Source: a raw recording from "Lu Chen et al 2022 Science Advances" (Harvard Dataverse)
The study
The archive holds miniscope calcium imaging and behaviour video of head-fixed mice given air, heat or von Frey filament stimuli to the face, with full whiskers or no whiskers, plus fibre photometry sessions and analysis code. This clip is not one of those experiments: it is the demo recording bundled with the MIN1PIPE analysis software.

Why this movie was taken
It is a sample one-photon calcium recording made with a UCLA Miniscope and supplied with the software; why it was originally recorded is not stated. It is inferred to show neurons in a living rodent brain. Species, brain region, calcium indicator, any stimuli and pixel size are unknown. Left: raw fluorescence. Right: dF/F of the same field, lightly smoothed; brighter means more calcium, black is each pixel's own 20th percentile over time and white is +184%. The whole clip is shown, 0-50 s, as 250 frames of 0.2 s, each the mean of 4 original frames (20 Hz, inferred from the demo script), so faster changes are blurred. Enlarged 2x with fixed contrast. It is not motion-corrected, so tissue shifts can brighten edges in the dF/F panel. No scale bar.

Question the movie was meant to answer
No biological question is stated. What can be asked: where and when does fluorescence change in this field, and do any changes look like calcium signals, tissue movement or overall brightness shifts?

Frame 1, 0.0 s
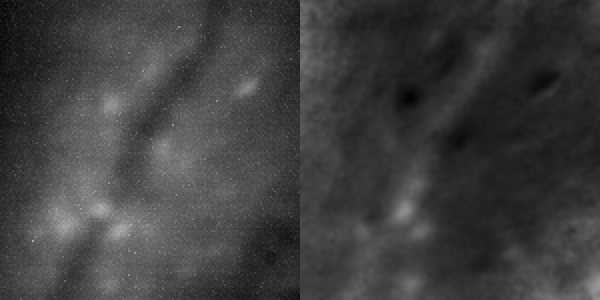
The system is probably a patch of living rodent brain whose neurons carry a fluorescent calcium indicator. When such a neuron fires, voltage-gated channels admit calcium, the indicator binds it and brightens within a fraction of a second, then fades over roughly a second as pumps and buffers clear the calcium. Several compact bright bodies in the raw image are probably somata, sitting in a diffuse haze from out-of-focus cells and neuropil. The dark, sloping band between them is most likely a blood vessel, whose haemoglobin absorbs light. The recording can test whether individual cells brighten independently, or whether tissue movement and shared background account for the changes.

At the start, two neighbouring bodies beside the lower vessel stand moderately above their own baselines, so they may hold raised calcium or be decaying from earlier activity; one frame cannot tell. Three other places sit at or below baseline, each slightly offset to the same side of a bright body in the raw image, and a pale streak follows the vessel. That pattern suggests that the tissue is displaced from its usual position, so part of the signal at the lower pair could also be movement. No population-wide burst is evident.

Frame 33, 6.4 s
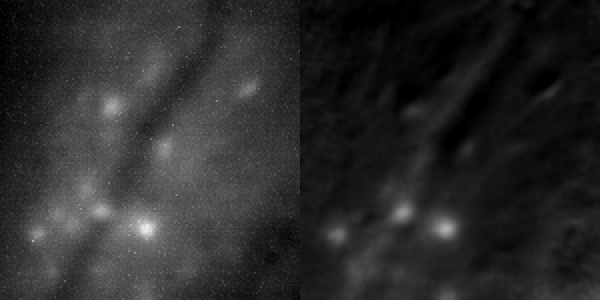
Individual cells probably fire in succession here, on top of a separate rise in shared background. By 1.0 s the whole field brightens, then falls back by about 4 s. The fractional rise is largest over the dim vessel and margins, which suggests added diffuse light, such as out-of-focus neuropil or cell fluorescence or stray light, rather than every in-focus neuron firing. The vessel streak I attributed to displacement at the start was therefore probably partly this haze.

As the haze clears, cells on both sides of the lower vessel stand out by 3.2 s. The near-right cell then fades while another farther right rises by 4.2 s and stays bright. The far-left cell and one below it peak around 5.4 s, then dim. These independent, compact changes fit calcium entry during firing and slower clearance. The body beside the vessel stays raised throughout, perhaps through repeated firing. Paired dark and bright edges at 6.4 s, along the vessel and upper bodies, indicate that the tissue has shifted.

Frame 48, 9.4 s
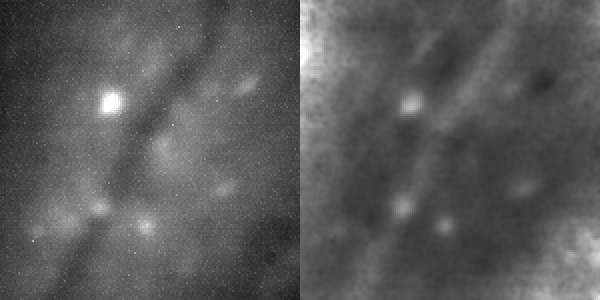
The neuron left of the upper vessel has probably fired a sustained burst, its calcium climbing from near baseline at 6.8 s to a high level by 8.4 s and staying there. Tissue shift does not explain this: the paired edges around it weaken by 7.4 s, and the whole body then brightens in the raw image without a matching dark side.

Other cells act on their own schedules. One at the far-left margin flares near 7.4 s and is gone by 8.0 s. One right of the lower vessel appears by 7.4 s, peaks around 8.0 s and dims. Another near the top shows only around 8.4-8.8 s. The cell just right of the lower vessel declines steadily, consistent with calcium clearance as firing stops, while its vessel-side neighbour stays raised.

Between 8.8 and 9.4 s the shared background surges again, with the largest fractional rise at the dim margins and along the vessel. As at 1.0 s, this suggests added diffuse light, perhaps synchronous neuropil activity, though an illumination change remains possible.

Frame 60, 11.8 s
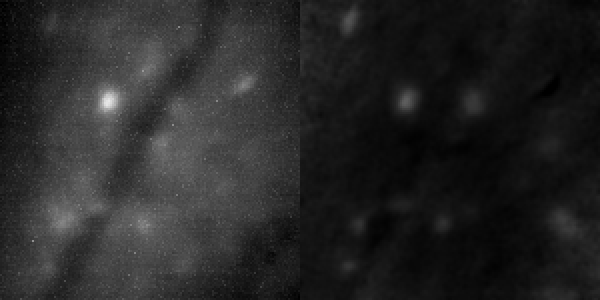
The shared background rises and clears as one wave while individual neurons keep their own timing. The diffuse light peaks near 10.2 s, eases to a plateau by 11.0 s, then drops most of the way to baseline between 11.2 and 11.6 s. It adds nearly the same absolute light to the dim margins, the vessel and the brightest tissue, and fixed structures keep their contrast. A brighter lamp would have raised that contrast, marked defocus would have lowered it, and neuropil calcium should have followed the uneven resting fluorescence and faded gradually. Stray light is therefore the likeliest source, though a broad out-of-focus contribution remains possible.

Beneath the wave, the vessel-side cell that had stayed raised fades by about 11.0 s, and the small cell farther right dims, so their firing has probably slowed or stopped. A cell just right of the upper vessel brightens by 10.2 s and still stands out once the haze clears, which supports a real calcium rise. Others flare briefly: one at the lower left near 10.6 s, another above it near 11.4 s, and an elongated one at the upper left by 11.8 s. The bright upper neuron still holds raised calcium at the end. The tissue shifts slightly around 11.0 s, which probably explains the dark edge at the upper-right body.

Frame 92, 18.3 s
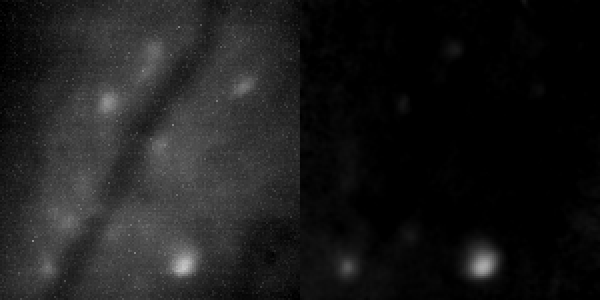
One neuron well to the right of the lower vessel now probably fires a strong, sustained burst while the shared background is silent. Its calcium is only slightly raised at 15.1 s, high by 16.1 s and highest near 17.3 s, then begins to fall by 18.3 s. The fast rise suggests calcium entering faster than it is cleared, and the later dimming suggests that firing is easing. The raw image shows the same compact body brightening with no dark partner, which argues against movement. Its soft halo is probably scattered light.

The bright upper neuron fades gradually to near baseline by about 16 s, slower than the one-second decay I gave at the start, so firing may have tapered or the indicator may be slow. Elsewhere, transients are brief and scattered: several cells along the vessel at 12.9 s, the upper-left elongated body again at 14.1 s, and one at the lower left by 18.3 s. The cell right of the mid-vessel rises at 12.9 s, fades and rises again at 15.1 s, consistent with separate bursts.

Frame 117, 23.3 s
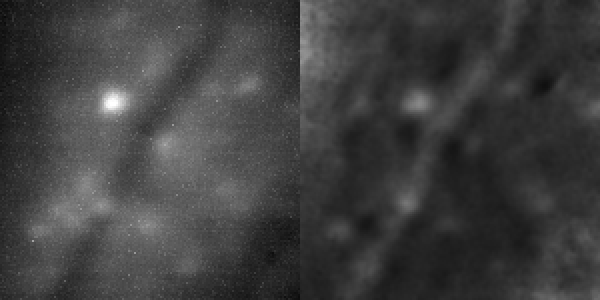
More neurons become active here, with overlapping timing, before the brain jolts sideways. As the strong lower-right neuron fades from 18.3 to 20.9 s, its calcium is probably clearing; a brief lobe beside it at 19.1 s may be a close neighbour firing. The far-left cell peaks near 20.9 s, with rises right of the mid-vessel and lower vessel, and the upper neuron, active earlier, climbs again from 20.5 s. By 21.7 s others light up near the right and upper-left margins. Most then dim by 22.5 s, while the upper neuron stays high. This looser clustering could reflect common input, but one episode cannot show that.

At 23.1 s the vessel and the bodies on both sides of it lurch together toward the right margin by about half a cell width, leaving a bright strip over the vessel and dark partners beside several bodies. By 23.3 s most of that displacement is gone, yet the frame is smeared and diffuse light is at its highest. Because this haze accompanies the jolt, movement is a likelier cause than neuropil firing. The spot on the lower vessel is probably a vessel-side cell partly carried over normally dark tissue, though its own calcium may also be rising, and the upper neuron's weaker fractional signal need not mean less firing.

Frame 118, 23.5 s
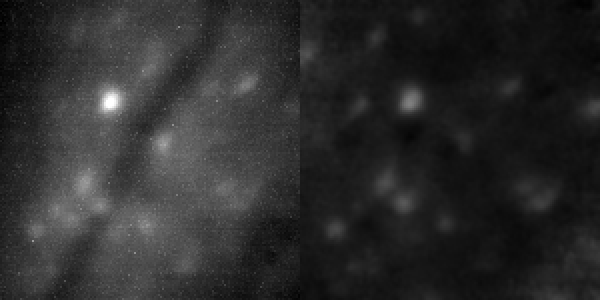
The tissue settles back to its usual position while several neurons keep their calcium raised. The shared haze collapses within 0.2 s, just as the upper neuron changes from sideways-smeared to compact. Calcium across many cells and neuropil would probably not clear that fast, so this haze is better explained by the movement itself, through defocus, smear or stray light.

The upper neuron remains strongly bright in the raw image, so its calcium is still high and its weaker fractional signal at 23.3 s was probably at least partly blur. The vessel-side cell, the right-margin cell and a pair at the lower right also stay above baseline without the haze, which favours real calcium rises. The far-left cell sharpens too, but refocusing alone could explain that. The dark patch just below the upper neuron was there before the jolt and remains now that the tissue is back, so it is more likely a body that is bright at rest and currently low in calcium than a sign of displacement.

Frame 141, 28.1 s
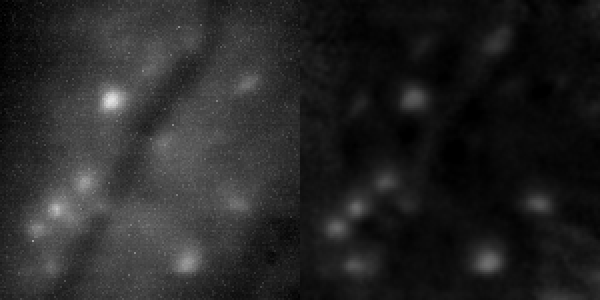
A local group of neurons beside the lower vessel probably fires nearly together, then its members separate in time. By 24.3 s five compact bodies there are bright at once within a haze centred on them, and their peaks fall between about 24.1 and 24.7 s, the far-left cell last. That local focus argues against a lamp change, and the same bodies stay in place and brighten in the raw image, so movement is unlikely. Shared input could explain the clustering, with the haze coming from scattered light and local neuropil.

Most of the group loses half its signal within about 1 s as calcium clears. Three members, the cell at the top of the group, the far-left cell and one below it, then rise together again near 26.9 s while the vessel-side cell stays low, and another member follows alone near 27.9 s. The group therefore recombines in part rather than firing as a fixed unit.

Elsewhere, the neuron near the lower margin that burst around 17 s fires again, with a small step at 25.1 s and a strong peak near 26.7 s, then declines. Cells beside the upper vessel and near the top flare around 26.5-27.3 s. The long-active upper neuron stays high to about 27.5 s and then dims, probably as its firing slows.

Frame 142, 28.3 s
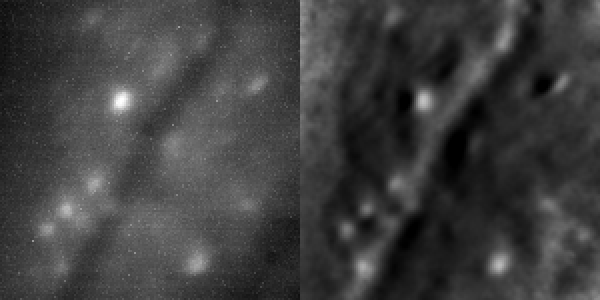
The brain tissue jolts sideways under the lens within 0.2 s, and most of the apparent activity comes from that movement rather than from firing. The vessel and the cell bodies on both sides of it all shift toward the right margin by roughly half a cell width and keep their spacing. Tissue now lies where the absorbing vessel usually sits, leaving a bright strip, while the vessel darkens the tissue on its other side. The upper-right cell shows a matching dark-bright pair.

The upper neuron, the lower-margin neuron and the lower-left group remain bright in the raw image, so they probably still hold raised calcium. The upper neuron's sharper, brighter body could reflect refocusing, as could the fading of the cell at the far right of the lower vessel. A faint body appearing near the top may be firing or entering focus. Diffuse signal also rises at the margins with the shift, as at 23.3 s, strengthening the link between sudden haze and movement. In other miniscope recordings, animal movement often shifts the brain this way; behaviour here is unknown.

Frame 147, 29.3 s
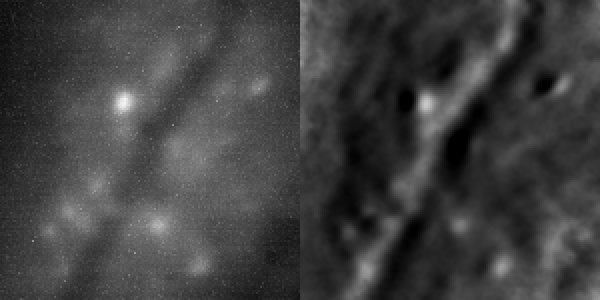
A neuron just right of the lower vessel probably begins firing while the tissue stays displaced. Its body emerges from diffuse signal at 28.9 s and is compact and bright by 29.1-29.3 s. The raw image shows the same rise without a dark partner, and it persists when the cell is followed as the tissue moves, so calcium entry is likelier than movement.

The lower-left group fades over this second, as expected when firing stops and calcium clears, but fixed structures also lose about a tenth of their contrast, so slight defocus may add to the loss. The lower-margin neuron dims more slowly.

The displacement itself is not steady: it grows from about half to about three quarters of a cell width by 28.9-29.1 s, then eases slightly by 29.3 s. Shared haze also peaks near 28.9 s and eases, and the contrast loss points the same way, so brain movement that includes some depth or tilt is a likelier source of this haze than neuropil. The upper neuron appears to peak in fractional signal near 28.9 s, but followed as it moves it declines steadily, so this is not a separate burst.

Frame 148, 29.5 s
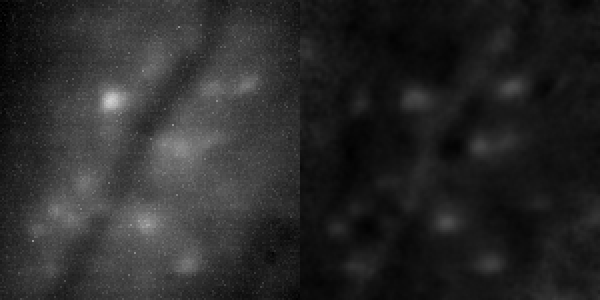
The brain tissue springs back toward its usual position within 0.2 s, so most of the change is mechanical rather than neural. The vessel and the bodies on both sides of it move left together, and the vessel's paired bright and dark edges nearly vanish. The diffuse dF/F signal collapses in the same step and fixed structures begin to regain their contrast, too fast for calcium to clear across the field, which makes a depth or focus change a likelier source of the recent haze than neuropil.

The neuron right of the lower vessel travels back with the tissue and still stands above baseline, which supports the calcium rise I inferred for it. The upper and lower-margin neurons also keep raised signal; their sideways smear probably comes from averaging across the movement.

Two sites now stand out: a cell right of the upper vessel, and a body with an elongated neighbour right of the mid-vessel. The first was already modestly raised during the displacement and rises further now, so it is probably firing. The elongated neighbour appears abruptly and could be firing too, though smear or sharper focus could also reveal it. Small dark patches show that some displacement remains.

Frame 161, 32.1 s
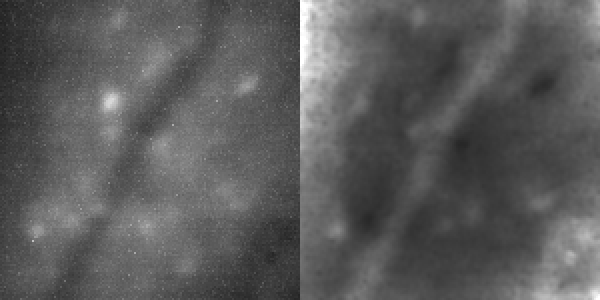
Two neighbouring neurons right of the lower vessel probably fire one after the other, before shared light floods the field. The first brightens by 29.9 s and peaks near 30.3 s; its lower neighbour overtakes it by 30.9 s, and both then fade over about a second. Distinct bodies with different timing in steady tissue argue for separate calcium entry rather than movement. The far-left cell also rises by 29.9 s and stays high to about 31.3 s, while a cell beside the upper neuron flares briefly near 30.3 s. The elongated body right of the mid-vessel that appeared at 29.5 s fades by about half by 29.9 s and further by 30.5 s, after the tissue has settled, so it was probably brief activity.

From 31.3 to 32.1 s haze builds strongly at the margins and over the vessel, yet the vessel and bodies hardly move. This surge therefore does not need a sideways jolt. It adds similar absolute light to dim and bright tissue, and fixed structures keep their contrast, so stray light is likelier than a depth change or neuropil firing, though diffuse neural activity is not excluded. A cell near the top stands out at 31.7 s and weakens against the haze.

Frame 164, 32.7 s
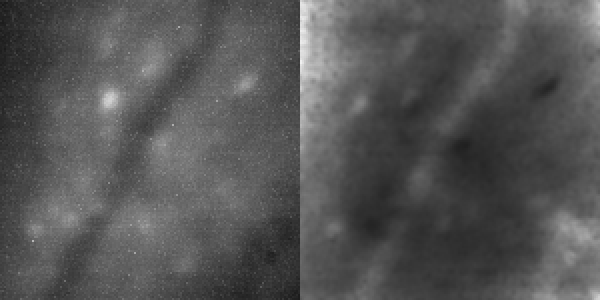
The shared light holds at its crest and only then begins to drain, so its time course is not that of decaying calcium. It stays at its highest level through 32.3 and 32.5 s and dips slightly by 32.7 s, with the margins and vessel still well above baseline. The tissue moves only slightly, with the upper neuron shifting a little upward at 32.5 s, and fixed structures keep their contrast, so a depth change is unlikely to have produced the haze.

The cell at the far right of the lower vessel and the cell near the top fade into the background, probably as their firing slows. A cell left of the upper neuron grows clearer from 32.5 s, and an elongated body above that neuron emerges in both views by 32.7 s; both may be starting to fire.

The upper neuron remains brighter than its surroundings in the raw image and is still losing the calcium left from its long burst. Its fractional signal barely differs from the haze because the same added light counts for less in a body that is bright at rest, which probably also explains the dark patch at the upper-right cell.

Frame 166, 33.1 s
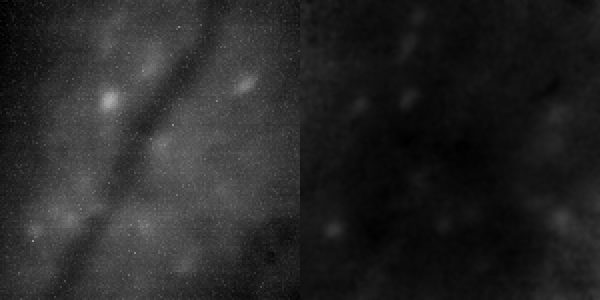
The shared light drains almost completely within 0.4 s, too fast to fit easily with calcium clearing from many cells at the rates seen in single neurons here, and most of the fall comes at a steep, steady pace rather than slowing early as a decay should. The vessel and bodies hardly move while the raw image darkens by a similar absolute amount everywhere, and fixed structures stay equally sharp. Stray light is therefore likelier than neuropil firing or a depth change, though neural activity is not excluded.

With the haze gone, the cell at the far right of the lower vessel is nearly back to baseline, so its calcium had been clearing beneath the haze. A faint spot closer to the right margin and lower than that cell is a different body, perhaps weakly active. The far-left cell stands out more clearly. The elongated body above the upper neuron is clearest at 32.9 s and dims by 33.1 s, perhaps after a brief burst. The cell left of that neuron fades, and the neuron itself shows a small remaining rise, best explained by the slow tail of its earlier burst because the tissue is close to its usual position.

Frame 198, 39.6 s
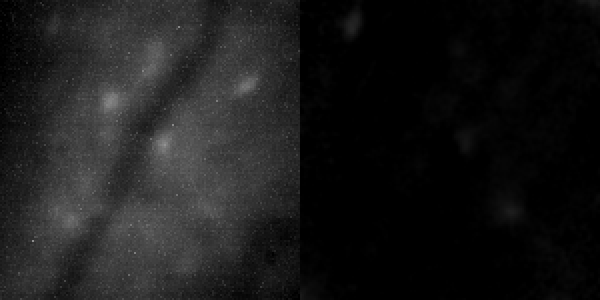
The local network passes through its quietest spell so far, with only a few neurons probably firing, then begins to reactivate. By 34.1 s the cell right of the mid-vessel and one at the right margin brighten. By 35.3 s most of the field has dropped to or below its own baseline. A neuron just below the upper neuron then stands out in both views and fades over 1-2 s, consistent with a brief burst in steady tissue.

At 37.3 and 38.6 s almost no cell rises above baseline. The raw background is also dimmer, but a cell's contrast with its immediate surroundings does not depend on that shared light, and it too shows almost no abrupt rise between about 36 and 39 s. The quiet is therefore probably real for the brighter cells, though weak or deep firing could escape.

By 39.6 s the elongated upper-left cell, the mid-vessel cell and another right of the lower vessel are bright again. The vessel stays nearly fixed and the bodies lack dark partners, so renewed calcium entry is likelier than movement, though focus could contribute.

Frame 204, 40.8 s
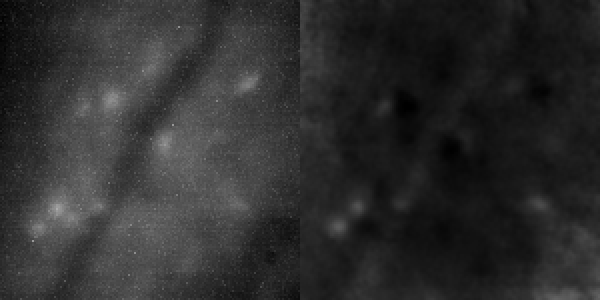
Neurons on both sides of the lower vessel probably fire almost together, after two cells right of the vessel higher up. The mid-vessel cell and a cell right of the upper vessel brighten by 39.8 s. At 40.0 s two adjoining lower-left cells, one at the vessel edge and one at the far right rise together, and by 40.2 s they stand out. The lower-left pair emerges as new bodies in the raw image, so calcium entry is likelier than displacement. This area also fired as a group near 24.3 s, and the lower-left pair and the vessel-edge cell took part then too; a repeat with shared members modestly strengthens the case for shared input.

Timing still differs between cells: the inner member of the pair peaks at 40.2 s and dims by 40.8 s, while the outer one rises again to a later peak near 41 s. A far-left margin cell flares briefly near 40.4 s, and one left of the upper neuron peaks near 40.6 s.

Dark patches on the same side of three steady bodies suggest a small tissue shift, which may exaggerate the mid-vessel cell's fading. By 40.8 s, haze returns at the margins; its source is unclear.

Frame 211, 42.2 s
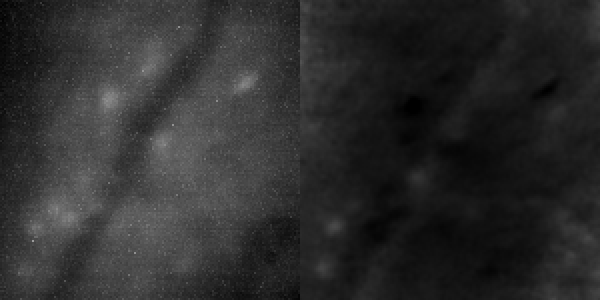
Shared light floods the field and drains without the slow decay expected from calcium, so this surge is probably largely non-neural. It builds from 40.8 to 41.4 s, remains high at 41.8 s and is nearly gone by 42.2 s, with the largest fractional rise again at the dim margins and over the vessel. In absolute terms the added light is nearly the same in dim and bright tissue, and fixed structures stay sharp, so stray light is favoured over a depth change, though a neuropil contribution remains possible. By 41.8 s the tissue shifts by only about a tenth of a cell width, mostly toward the top of the field. That small movement comes after the haze is established and before its main fall, so it did not start the haze.

Beneath it, the lower-left group quiets: the inner cell fades first, while the outer one stays high to about 41.4 s and then declines, as expected when firing stops and calcium clears. The far-right cell does not reappear once the haze lifts, so its calcium has probably fallen too. A cell below the group emerges in both views from 41.8 s, probably starting to fire. A faint spot over the mid-vessel from 42.0 s could be a vessel-side cell or shifted tissue.

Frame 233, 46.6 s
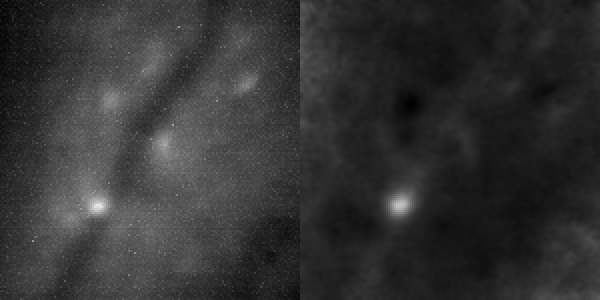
A neuron on the left edge of the lower vessel probably fires a strong burst after a quiet spell. It shows only a weak rise at 43.0 s, falls to near baseline by 45.8 s, then becomes the brightest cell in the field by 46.6 s. Its raw image brightens as a compact body with no comparable dark partner while the vessel barely moves, so rapid calcium entry is likelier than displacement; its rise also far exceeds the returning haze.

Before that, a few cells act separately: the elongated upper-left cell is active at 43.0 s, nearly fades, and rises again by 45.2 s, consistent with two bursts. One near the upper right and one at the lower margin stand out at 45.8 s. The cell below the lower-left group is gone by 43.0 s, so its activity was brief at most.

The haze at 46.6 s is strongest at the margins, so the single burst cannot explain it. The upper neuron sits in a dark patch within it, suggesting low calcium or slight displacement.

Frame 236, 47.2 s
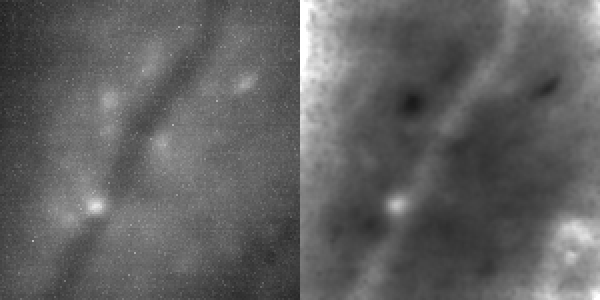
The neuron at the vessel's left edge has probably passed the peak of its burst, while shared light floods the field around it. Its contrast with the surroundings is highest near 46.6-46.8 s and has dropped by about a fifth by 47.2 s, even when it is followed through a slight tissue shift, so its calcium is likely falling.

The haze climbs steeply to 47.0 s, then levels off by 47.2 s. It again produces the largest fractional rise at the margins and over the vessel, where resting signal is lowest, because nearly the same absolute light is added everywhere. The upper neuron and upper-right cell are bright at rest, so the same addition raises them proportionally less; their dark patches need not mean displacement alone, as I often suggested, though low calcium may contribute. Fixed structures stay as sharp as before, so a depth change is unlikely; stray light is the likeliest source, with diffuse out-of-focus neural activity not excluded.

A small body just below the upper neuron becomes clearer in the raw image but produces no distinct dF/F peak. A general refocusing would have sharpened its neighbours too, so either a brief calcium rise hidden by the haze or a small local movement could explain it.

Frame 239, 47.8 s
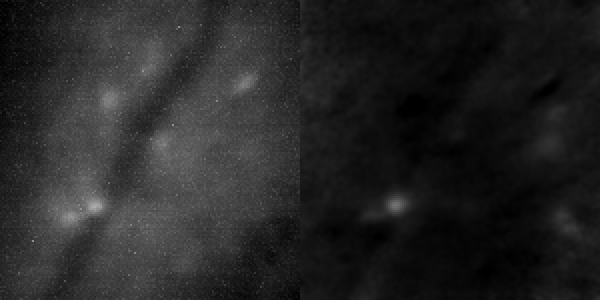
The shared light drains away faster as it falls, the opposite of calcium clearance, which should slow toward baseline. It eases at 47.4 s, drops further by 47.6 s and is almost gone at 47.8 s, including over the vessel and margins. This fourth fast fall, after those near 11.4, 33 and 42 s, comes with the vessel nearly still and fixed structures equally sharp, so it again favours stray light over neuropil firing or a depth change.

The neuron at the vessel's left edge stays clearly above baseline without the haze, so its calcium is real and is probably clearing after the burst. Its outer neighbour brightens as a compact body at 47.4-47.6 s against the darkening tissue and is already dimming by 47.8 s, which fits a brief, modest burst. The small body below the upper neuron fades as the haze goes; whether it had fired or moved stays open.

The upper neuron's dark patch largely merges into the dark field, supporting the proportional explanation, while the upper-right cell's thin dark sliver persists, suggesting slight displacement there. Faint spots near the right margin could be weak activity that the haze had masked.

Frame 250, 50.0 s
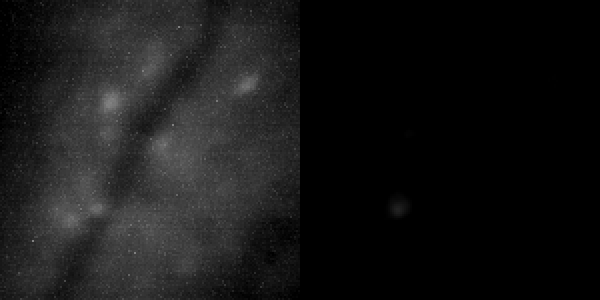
The recording ends as the neuron at the vessel's left edge clears calcium after its burst while most of the network falls quiet. Its signal drops quickest up to about 48.6 s, then lingers as a faint spot to 50.0 s. This slowing tail fits calcium leaving the cell and the indicator, and contrasts with the haze, which fell faster toward its end.

Two cells toward the upper-left margin flare by 48.2 s, one as a new elongated body in the raw image. Both lose half their signal within about 0.6 s, so they probably fired briefly. A pair right of the mid-vessel rises weakly around 48.6-49.0 s, while the faint right-margin spots fade. The upper neuron also brightens near 49.0 s, faintly in dF/F and clearly in the raw image, and loses most of this within 1 s while neighbouring structures stay equally sharp. A small burst is therefore likelier than refocusing.

By 49.6 s nearly the whole field lies at or below baseline and the raw background has dimmed, so weak firing may be hidden and the last neuron's remaining calcium understated. Bodies on both sides of the vessel have shifted slightly together since 47.8 s.

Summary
The field is probably living rodent brain, where firing lets calcium into neurons, the indicator brightens, and the signal fades as calcium is cleared. Individual neurons mostly kept their own timing. The neuron left of the upper vessel was bright from about 8 s, faded by about 16 s, climbed again from 20.5 s, stayed high to about 27.5 s and then decayed slowly. One neuron near the lower margin, right of the vessel, burst twice, peaking near 17.3 and 26.7 s. Cells around the lower vessel rose together near 24.3 s, partly again near 26.9 s, and near 40.2 s. Activity was sparsest around 36-39 s. A strong burst at the vessel's left edge at 46.6 s decayed to a faint spot by 50.0 s.

Two other processes overlay this firing. The tissue jolted sideways by about half a cell width at 23.1 s, returning within 0.4 s, and by half to three quarters of a cell at 28.3-29.3 s, springing back at 29.5 s. Shared light surged near 1, 10, 32, 41 and 47 s without such a jolt, and more weakly with the two jolts.

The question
The movie answers this partly. Calcium-like signals are clear in compact cells that brighten in place and fade gradually: the lower-margin neuron in both bursts (15-21 and 25-28 s) and the vessel-edge neuron (46-50 s). Signals halved in about 0.6 to 2 s, depending on the cell. Tissue movement is also clear: the vessel and bodies move together at 23.1, 28.3 and 29.5 s, leaving paired bright and dark edges. Overall brightness shifts are clear too. The large surges add nearly the same absolute light to dim margins, vessel and bright tissue, so their fractional rise is largest where the tissue is dimmest. Fixed structures keep their contrast through them, and the falls near 11.4, 33, 42 and 47.6 s are steep. This favours stray light over lamp brightening, a marked depth change or neuropil firing, but does not prove it. During the 28.3-29.3 s jolt, contrast did drop by about a tenth or more, so defocus probably contributes there. Weak spots during haze or displacement, as at 0.0 and 23.3 s, remain ambiguous. Neuron identity, stimulus and behaviour cannot be determined.

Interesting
1. Lower-vessel cells brightened together near 24.3 s, in part near 26.9 s, and near 40.2 s, with at least three cells common to the 24.3 and 40.2 s episodes. Near-coincident onsets in three or more of five of these cells were more frequent than in time-shifted versions of the same traces. They could share input or belong to a local ensemble. Confidence is moderate at best: the cells were chosen after seeing them fire together, episodes are few, and scattered light can mix neighbours. Motion-correct and demix a longer recording, then repeat the time-shifted comparison.

2. Shared light repeatedly surged and often collapsed within about half a second. An almost uniform addition points to stray light; altered blood absorption or very diffuse neural activity is less likely but not excluded. I am confident of the surges and of their uniformity, and moderately confident of the cause. Record head acceleration and a calcium-insensitive reference channel, and check for light leaks.

3. The upper neuron stayed bright for seconds in two episodes, whereas upper-left cells near 48.2 s lost half their signal in about 0.6 s. This could mean sustained versus brief firing, different cell types or different calcium handling. Confidence is moderate for the contrast, low for the cause. Pair two-photon imaging with cell-attached recording and cell-type labels.

